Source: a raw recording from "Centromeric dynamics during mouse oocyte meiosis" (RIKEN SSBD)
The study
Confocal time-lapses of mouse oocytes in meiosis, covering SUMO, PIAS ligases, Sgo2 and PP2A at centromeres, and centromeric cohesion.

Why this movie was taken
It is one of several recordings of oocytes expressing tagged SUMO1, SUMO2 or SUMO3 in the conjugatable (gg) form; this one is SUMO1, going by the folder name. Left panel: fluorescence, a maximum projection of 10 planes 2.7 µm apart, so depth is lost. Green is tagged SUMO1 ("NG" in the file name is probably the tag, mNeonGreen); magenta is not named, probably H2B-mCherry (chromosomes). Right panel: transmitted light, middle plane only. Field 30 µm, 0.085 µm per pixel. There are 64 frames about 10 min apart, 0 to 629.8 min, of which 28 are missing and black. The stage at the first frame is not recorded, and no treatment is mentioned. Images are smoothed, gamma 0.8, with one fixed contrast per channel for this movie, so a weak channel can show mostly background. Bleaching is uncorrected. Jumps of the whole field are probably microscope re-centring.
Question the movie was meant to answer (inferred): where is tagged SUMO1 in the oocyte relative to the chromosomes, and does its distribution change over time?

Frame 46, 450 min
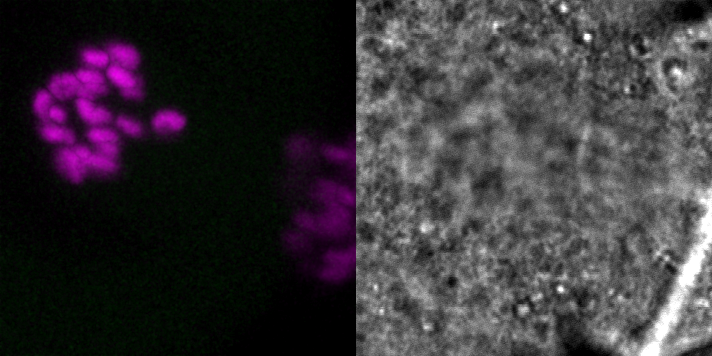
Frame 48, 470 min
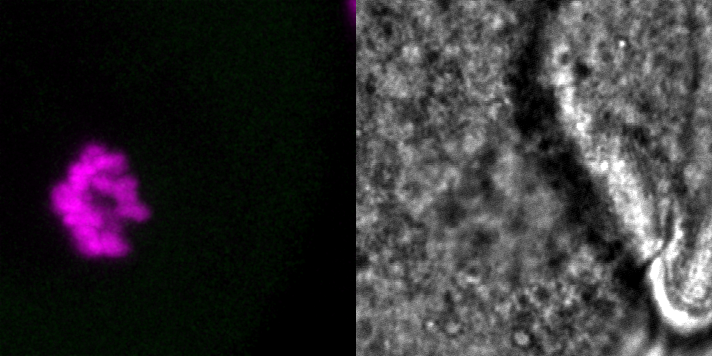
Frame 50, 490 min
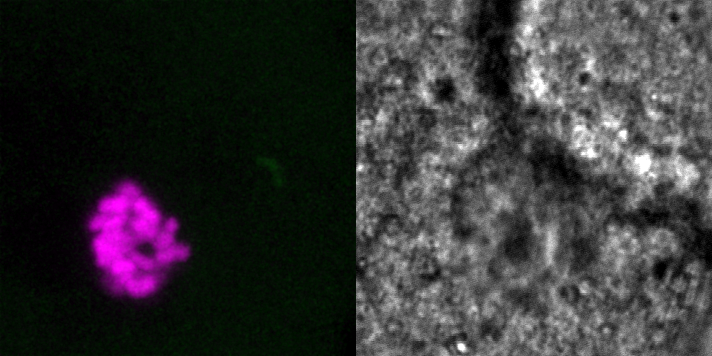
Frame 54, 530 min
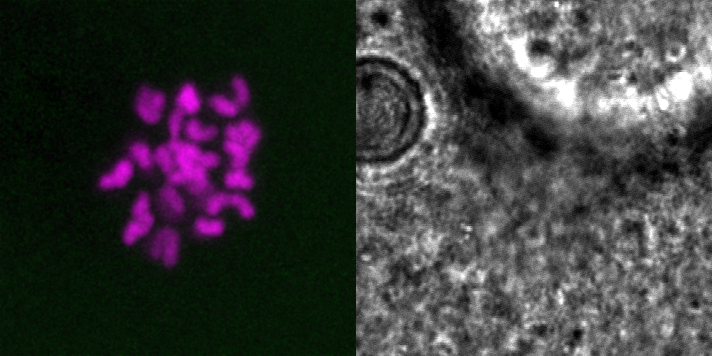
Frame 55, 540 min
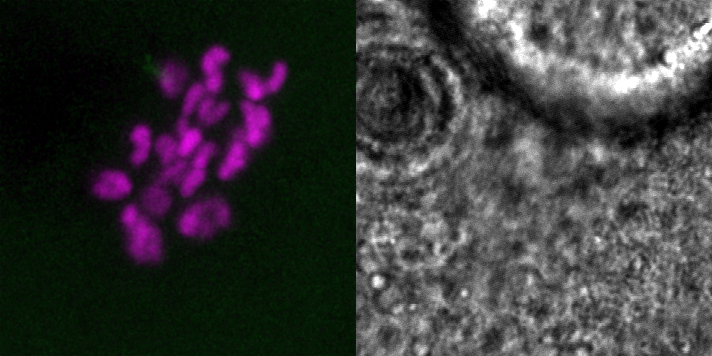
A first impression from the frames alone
A SUMO1 rod appears beside the polar body boundary, disappears and returns larger. Seen: a curved SUMO1 structure about 3 µm long at 490 min is out of view at 500 and 530 min. It is faint at 540 min and a bright rod about 6 µm long at 550 min, lying along the boundary. Inference: a midbody or central-spindle remnant may collect SUMO1, or a conjugate aggregate may grow at the closing junction. Lying along the boundary fits poorly with a midbody bridge crossing it. The jump from 540 to 550 min could be real growth or the structure entering the imaged depth. Bright SUMO1 structures near the polar body in three other SUMO1 oocytes of the dataset make a one-off speck unlikely.

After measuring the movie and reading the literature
A brief SUMO1 body near the polar body
In all four mouse eggs examined, a bright SUMO1-tagged body, 6–7 µm long at its largest, appeared after the first division in the region between egg and polar body, and in the one egg followed closely to the end it faded over about 30 minutes as the chromosomes regrouped.

What could not be tested comes first: there is no pore, ER, tubulin or midbody marker, no single planes and no free-tag control, so what the structure is made of, and why it forms, is open.

After the first meiotic division the egg normally goes straight into the second without rebuilding a nucleus. In this oocyte a SUMO1 rod appears near the new polar body boundary: 2.0 µm at 490 min, 3.2 µm at 540 min, 6.9 µm at 550 min, and gone in all remaining frames from 590 min. Nothing is detected at 500 and 530 min. Frames are missing and the early object lies elsewhere relative to the chromosomes, so 'disappears and returns' is not established, and the tenfold jump from 540 to 550 min may be entry into the imaged depth.

A comparable body is present after anaphase I in 4 of 4 SUMO1 oocytes. Its signal rises over several frames in 3 of 4, partly by entering the field in two of these. It looks outlined or ribbed in 3 of 4. Loss is followed in consecutive frames in 1 of 4: 1158, 651, 32, then nothing, as the chromosomes gather. Rising reporter level does not explain that oocyte, where background rose 1.4-fold and the body 12.6-fold; it explains more in L1. One of two SUMO2 movies shows a similar plate in one frame, so it is not exclusive to SUMO1; the other had not clearly divided.

Evidence against my preferred reading: red signal is weakly raised inside every body, no shell forms around the chromosomes, the side of the boundary differs between oocytes, and a SUMO2 plate occurs. Maximum projection could turn a tilted sheet into a rod or a hollow outline and displace it onto the junction; it could not create the signal.

I favour, at about 0.4, transient pore-bearing membrane holding SUMO1 conjugates. The same reporter marks envelope remnants and small rings in meiosis I, and SUMO1-RanGAP1 sits on annulate lamellae that come and go with division (PMC4671610). A midbody or central-spindle remnant is nearly as likely (0.35): it fits place and timing, though MKLP1 persists at metaphase II and this signal does not in L5. An aggregate of overexpressed reporter remains at 0.2.

The nearest opened paper is PMC4671610, in somatic cells. What may be new is only the place and stage: a SUMO1 body near the egg-polar body junction between meiosis I and II. The likely source paper and two older SUMO-1 oocyte papers could not be read, so absence from print is weakly tested.

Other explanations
Midbody or central-spindle remnant (about 0.35). For: place, post-anaphase timing; the midbody cap regresses by 2 h 20 min after anaphase onset. Against: MKLP1 persists between egg and polar body at metaphase II while this signal is lost in L5; a 6 x 4 µm hollow outline is wide for a closing bridge. In the overlays the body projects on the polar-body side of the boundary in L3 and L1 and on the egg side in L5; projection makes this weak evidence either way. A membrane sheet held by midzone microtubules would join both readings. 

Aggregate of overexpressed SUMO or tag (about 0.2). For: overexpression, rising reporter level, very bright, no control. Against: outlined shapes in 3 of 4, common stage in 4 of 4, fading in L5. 

Depth and field motion as the cause of the time course (not exclusive with the above): about 0.5 for the main movie's 490-550 min sequence; likely part of L3, and possible for the L1 loss; about 0.1 for L5, where f57 to f58 (width 4.4 to 2.2 µm) may be partly a turn edge-on. 

Debris, polar-body nucleus or display artefact (below 0.05): repeats 4 of 4, unsaturated in main f56, away from the polar-body magenta where that is in view.

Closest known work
Nearest opened: PMC4671610 (passages). Same: SUMO1-RanGAP1 on annulate lamellae that disassemble at division onset and re-form at its end. Differs: somatic cells; no meiosis, no junction. Left as new: a SUMO1-tagged body near the egg-polar body junction between meiosis I and II in mouse eggs. 
PMC10654508 (opened): mouse oocyte midbody with MKLP1 cap; same place and similar timing, but no SUMO in the passages read, and MKLP1 persists at metaphase II. 
PMC11496499 (opened): SUMO-2/3 only on chromosomes at anaphase I; no such body; SUMO1 not described in the passages read. 
PMC4616058 (opened): SENP3 between separating chromosomes; says SUMO-1 localises to spindles and names RanGAP1 as a target. 
PMC9194678 (opened): SUMO1 in oocyte nuclei and at the nuclear membrane; no meiosis I-II structure in the passages read. 
PMC13180977 (opened): RanBP2-dependent annulate lamellae in somatic cells. 
PMC6679583, PMC5222697 (not opened, abstracts only): SUMO-dependent ring complex and anaphase regulation in C. elegans oocytes. 
Not readable and most important: Ding 2018; Wang 2010 (PMC3322456, a check refused); Yuan 2014 on SUMO-1 in mouse oocytes.

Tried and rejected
A 6-SD blob search over all frames found the bodies but also gave false hits on dark backgrounds in L3 (f53-58 small objects), ignored. Saturation was rejected for main f56 and early growth elsewhere; L5 f57-58 and L1 f53-54 are 16-21% saturated, so those maxima are lower bounds. A SUMO1-only claim was dropped because of SUMO2 L14 f50. 'DNA-free' was dropped because red is weakly raised inside every body. 'Smooth growth and loss in all' was narrowed to the counts above. 'Lies along the boundary' is true in projection for main f56 only as an overlay on one transmitted plane. 

Could projection or excerpting have made it? Not its presence: it is bright, extended and in 4 of 4. But the maximum projection can make a tilted sheet look like a rod or an outline, stack several sheets into a hollow form and place an object above or below the junction onto it; the missing frames, field cropping and re-centring can make gaps, sudden growth and sudden loss.

